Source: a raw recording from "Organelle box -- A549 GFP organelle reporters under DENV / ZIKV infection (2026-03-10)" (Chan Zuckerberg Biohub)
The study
Live A549 human lung adenocarcinoma cells, each well carrying one GFP-tagged organelle marker, were imaged in 3D every 6 h on a spinning-disk confocal in two uninfected wells, one Dengue-infected well and one Zika-infected well. For this marker there are 62 fields: 31 uninfected, 16 Dengue and 15 Zika.

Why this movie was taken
It is one field of uninfected control well A3, a baseline for the infected wells; it was not chosen for what it shows. Left: GFP-tagged ACTB, a marker for the actin cytoskeleton, as a maximum projection that may not span the cells' whole depth, shown with gamma 0.7 and fixed contrast; the brightest parts can saturate. Right: label-free phase of the same field, one plane. Scale 0.353 µm per pixel. There are only 4 frames, at 0, 6, 12 and 18 h after the first; filming began a few hours after virus was added to the infected wells. Cells can move, divide or detach unseen between frames. Bleaching, drift and focus are not corrected. No channel reports infection, and fields of one well may overlap.

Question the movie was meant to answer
Without virus, what do the cells' shape, number, position and GFP-actin signal do over 18 h, if anything?

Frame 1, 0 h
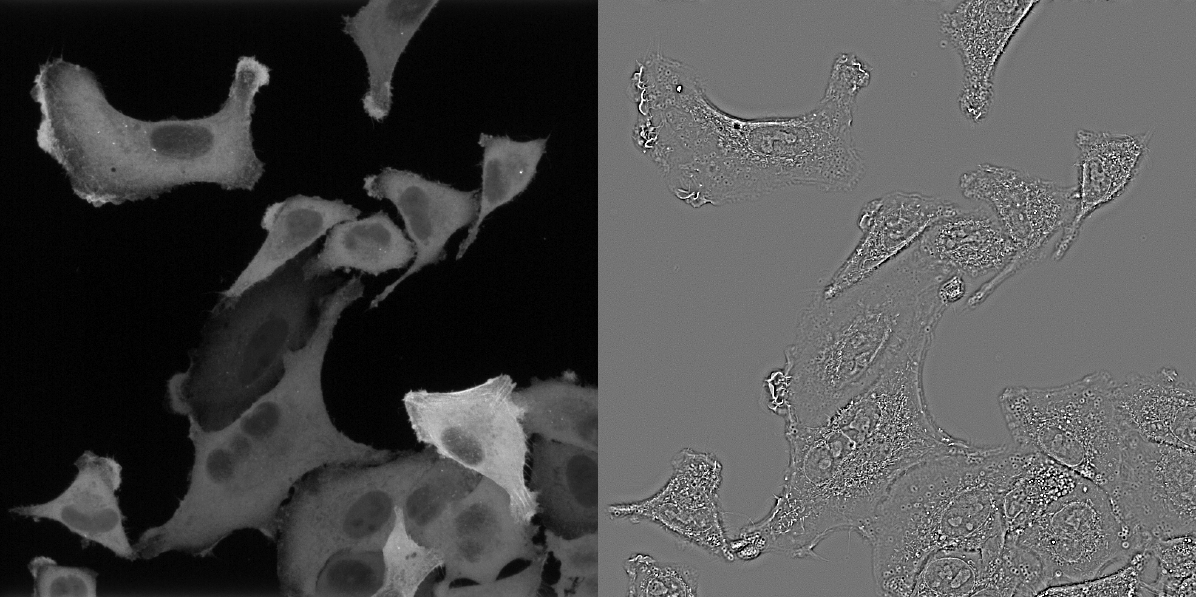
These are A549 cells, a lung adenocarcinoma line with an epithelial origin that grows in loose islands and can also crawl singly. Their actin cycles between soluble monomers and filaments: polymerisation pushes the membrane outward at lamellipodia and ruffles, while myosin pulls on bundled filaments anchored at adhesions. GFP-ACTB labels both pools, so a diffuse signal does not mean actin is absent, and brightness alone does not measure filament content. This uninfected field asks how far shape, position, number and signal drift without virus.

At the start the cells are spread, attached and sparse enough to have free edges. The isolated large cell concentrates actin in ruffles at both ends, also textured in phase, and holds a smooth concave margin between them, probably under contractile tension. Smaller neighbours carry thin tails, consistent with migration, though one frame cannot show movement. Most cells have a diffuse cytoplasmic signal around darker nuclei, as expected if much of the tagged actin is unpolymerised and kept largely out of the nucleus. One bright cell at the island's border shows clear stress fibres, while a well-spread neighbour of the central cells is very dim; unequal tag expression probably explains much of that range. One large central cell appears to hold several nuclei or a lobed one. No cell is plainly rounded for mitosis.

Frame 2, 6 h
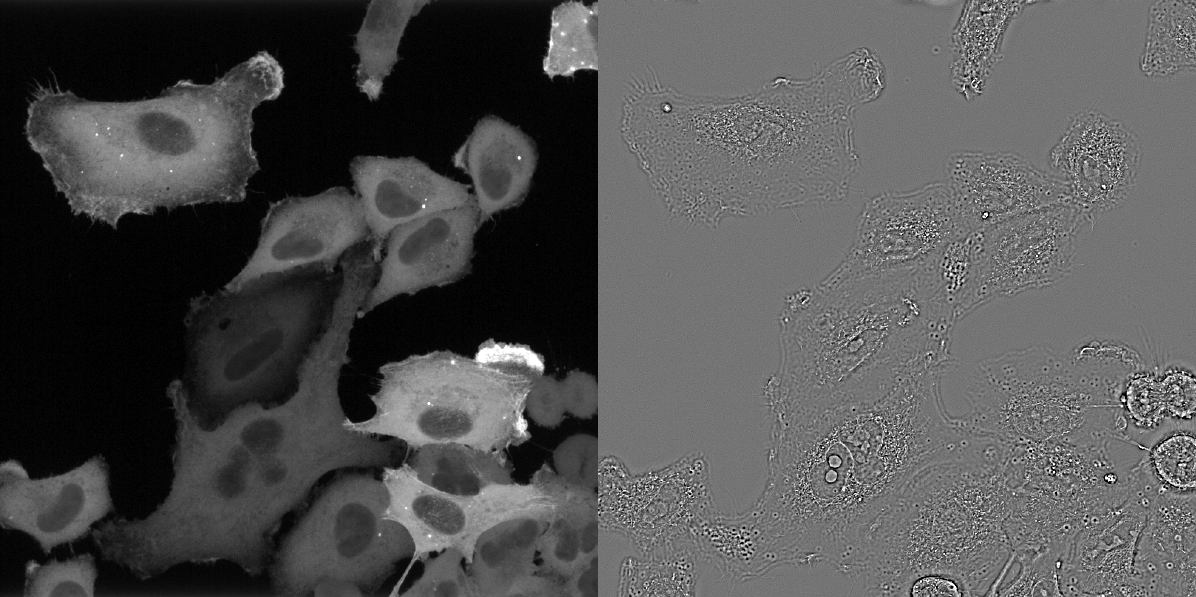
Without virus, these cells keep remodelling their actin and some are dividing. The isolated large cell has filled in its concave side and covers about a quarter more area (roughly 2,700 to 3,500 µm²), probably by actin-driven protrusion, leaving a broad body with one strongly ruffled end. The small neighbours have drawn in most of their thin tails, widened and packed together.

The stress-fibre-rich cell has shifted its body and reached toward the multinucleate cell. It carries actin arcs behind its free margin and an intense ruffled cap beyond them, across a thin, dimmer lamella, as expected from branched polymerisation at the front and contractile bundles behind. A second bright cell, already wedged into the island's border at 0 h, has pushed further in among its neighbours.

At the island's edge, spread cells have been replaced by a touching rounded pair, probably finishing division, and a single round cell with no dark nucleus, consistent with mitosis. Another refractile round cell sits at the field's border, partly out of view. Thin strands around the first three look like retraction fibres; division itself fell between frames. In phase the central cell now shows two lobed nuclear outlines abutting along a sharp line inside one shared granular cytoplasm, favouring two nuclei in one cell. Small bright puncta in several cells are of uncertain origin.

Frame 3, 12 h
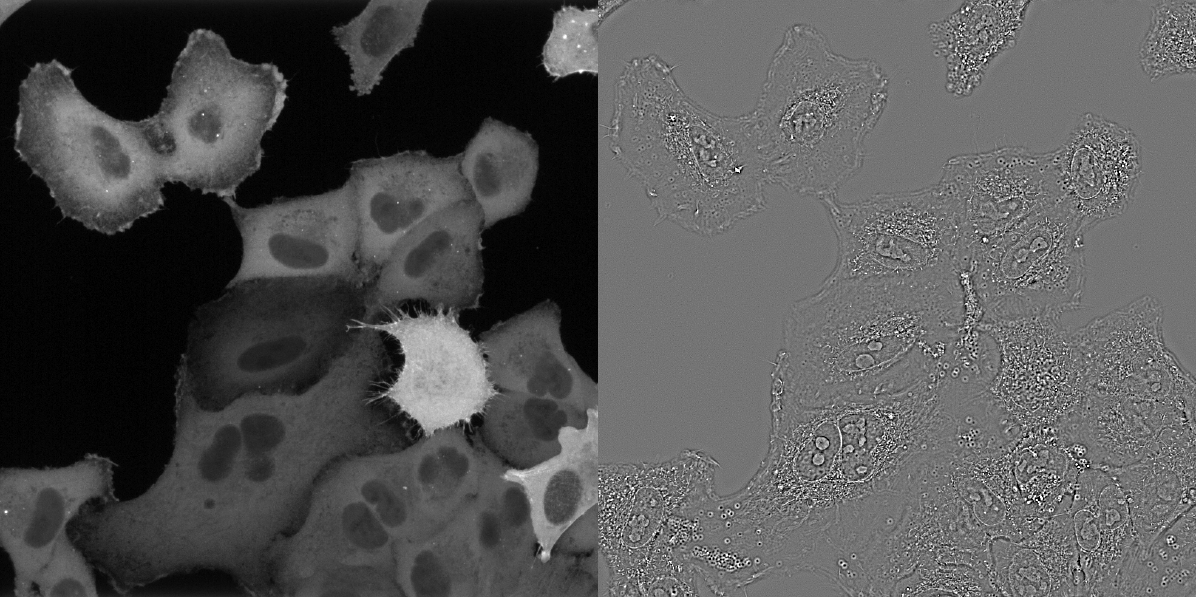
Uninfected cells are still dividing and re-spreading. Two cells of similar signal, meeting across a waist about 20 µm wide, now occupy the isolated large cell's place. They are probably its daughters: each has flattened with its own nucleus, smaller than the single earlier one, and a ruffled outer margin; the division itself was not captured. The earlier rounded pair has likewise been replaced by two adjoining spread cells with lobed nuclei, supporting the late-division reading, although the single round cell nearby could also have produced them. This re-spreading helps close the gap at the island's edge.

The bright cell with the actin cap appears to have compacted modestly, losing its lamella and visible stress fibres, although six-hour gaps leave its identity uncertain. Fine actin-rich processes surround it, probably retraction fibres left at old adhesions, perhaps with some filopodia. Its dark nucleus is no longer visible, so it may be entering mitosis, but it lacks the refractile rim of the earlier round cells in phase. Contraction, or cytoplasm masking the nucleus in projection, remains possible. Its cytoplasm is only slightly brighter than at 6 h, so its actin has mainly been rearranged and no large gain is shown. The multinucleate cell stays spread, its two nuclei still abutting.

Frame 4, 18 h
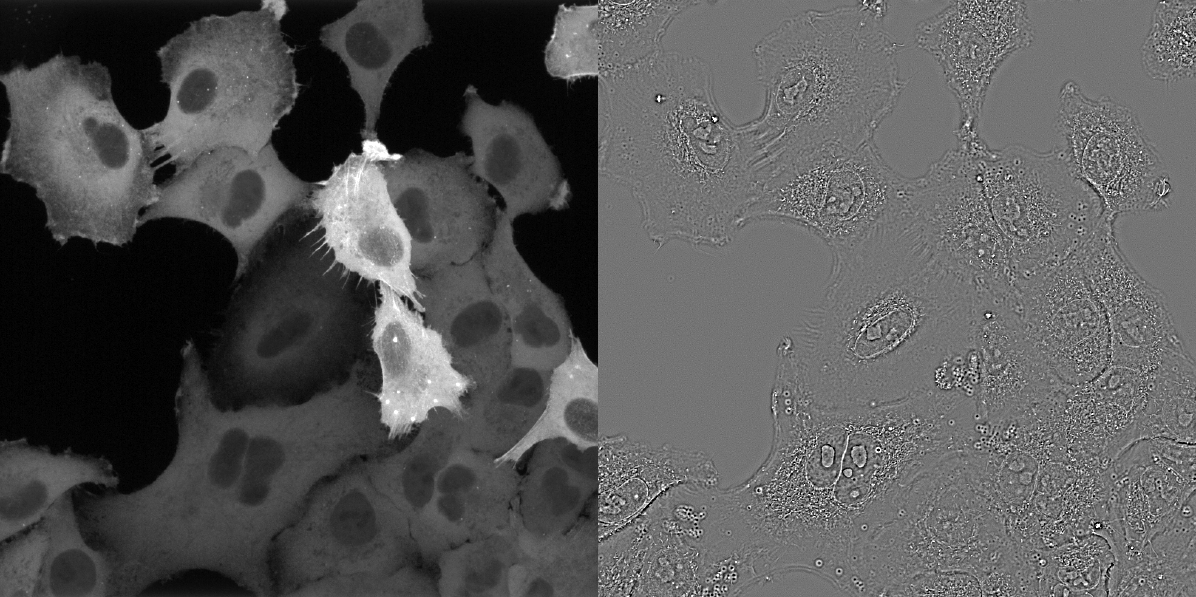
The bright compact cell has probably divided: two similarly bright cells now lie end to end where it stood and toward the smaller cells, each with one dark nucleus and their tapered ends meeting. This favours mitotic entry over simple contraction, but only moderately. Their combined projected area is about twice the compact cell's and their cytoplasm is 20 to 30% brighter, with no dilution to mark a split; re-spreading could explain the area, but a second bright cell could also have crawled in. One shows thick actin bundles behind an intense ruffled cap, probably its own, where it meets the tail of a formerly separate cell. Spikes along its flank look like retraction fibres or filopodia. The other carries bright puncta, possibly actin clusters or tag aggregates.

The isolated pair is loosening without having moved apart. Their nuclei remain about 35 µm apart, but gaps have opened in the broad junction, crossed by actin-rich strands that are probably retraction fibres, and the cells still touch at one margin. An island cell that had reached one of them now touches both. The re-spread cells at the island's other free edge have extended toward the small cells, joining that margin. The multinucleate cell persists undivided.

Over 18 h, then, uninfected cells divide, crawl and re-spread, raising the covered area from about 43 to 70% of the field with no field-wide actin loss, so rounding or bright compaction alone would not indicate infection.

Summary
A549 cells move and hold their shape by polymerising actin at ruffled margins and pulling on contractile bundles anchored at adhesions; they dismantle much of this to round up for division, then re-spread. At 0 h the cells were spread, with ruffles, thin tails and, in one bright cell, stress fibres. By 6 h the small cells had drawn in most of their tails and packed together, the bright cell had built an actin cap, and a rounded pair and two single round cells, one at the field's border, indicated mitosis. By 12 h two probable daughters had replaced the isolated large cell, still joined across a waist about 20 µm wide, the rounded pair had given way to spread cells, and the bright cell had compacted modestly. By 18 h two similarly bright cells lay there, probably its daughters; the isolated pair's junction had opened into strands without the nuclei moving apart, and island cells had advanced into free space. The dim and multinucleate cells remained throughout. Diffuse signal persisted, probably including much unpolymerised tagged actin.

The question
Partly. Without virus, cells changed shape substantially, shifted position and probably divided, while the cell-covered area grew from about 43 to 70% of the field and separate groups joined. The rounded cells at 6 h and the paired cells at 12 h show division best; the bright pair at 18 h is weaker evidence. Cell bodies in view rose from about 20 to about 25, but some are cut by the border and cells also crossed the field's edges, so net growth is uncertain. GFP-actin was redistributed among ruffles, bundles and compact bodies without a field-wide collapse: the typical signal of the less bright cells fell only about 13%, which spreading, bleaching or focus could explain. Six-hour gaps hide the divisions and weaken cell identities, while projection and saturation prevent firm claims about actin amount. Another uninfected field of the same well also contained round, refractile cells, but neither establishes rates or represents the well.

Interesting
First, the multinucleate cell persisted undivided in all four frames. From 6 h onward phase shows two lobed nuclear outlines abutting along a sharp line. That line is confined to where the nuclei meet and the granular cytoplasm around them is shared, so a hidden cell border is unlikely. Failed cytokinesis or fusion could have produced it. I am fairly confident of two nuclei, not of their origin. Membrane and DNA labels with frequent imaging would test this.

Second, GFP level seems to be a fairly stable cell trait: the dim cell stayed dim and probable sisters matched, although the bright pair was brighter than its presumed parent. Inherited expression differences are likely (moderate confidence). High expression might also promote bundles and ruffles, which is speculative. Sorting by GFP, lineage tracking and phalloidin staining could separate these.

Third, the bright pair at 18 h appears to overlap island cells, perhaps crawling over or under them, as weak contact inhibition would allow. Confidence is low because projection merges depths. The original z-stacks with a membrane marker would show whether cells truly stack.

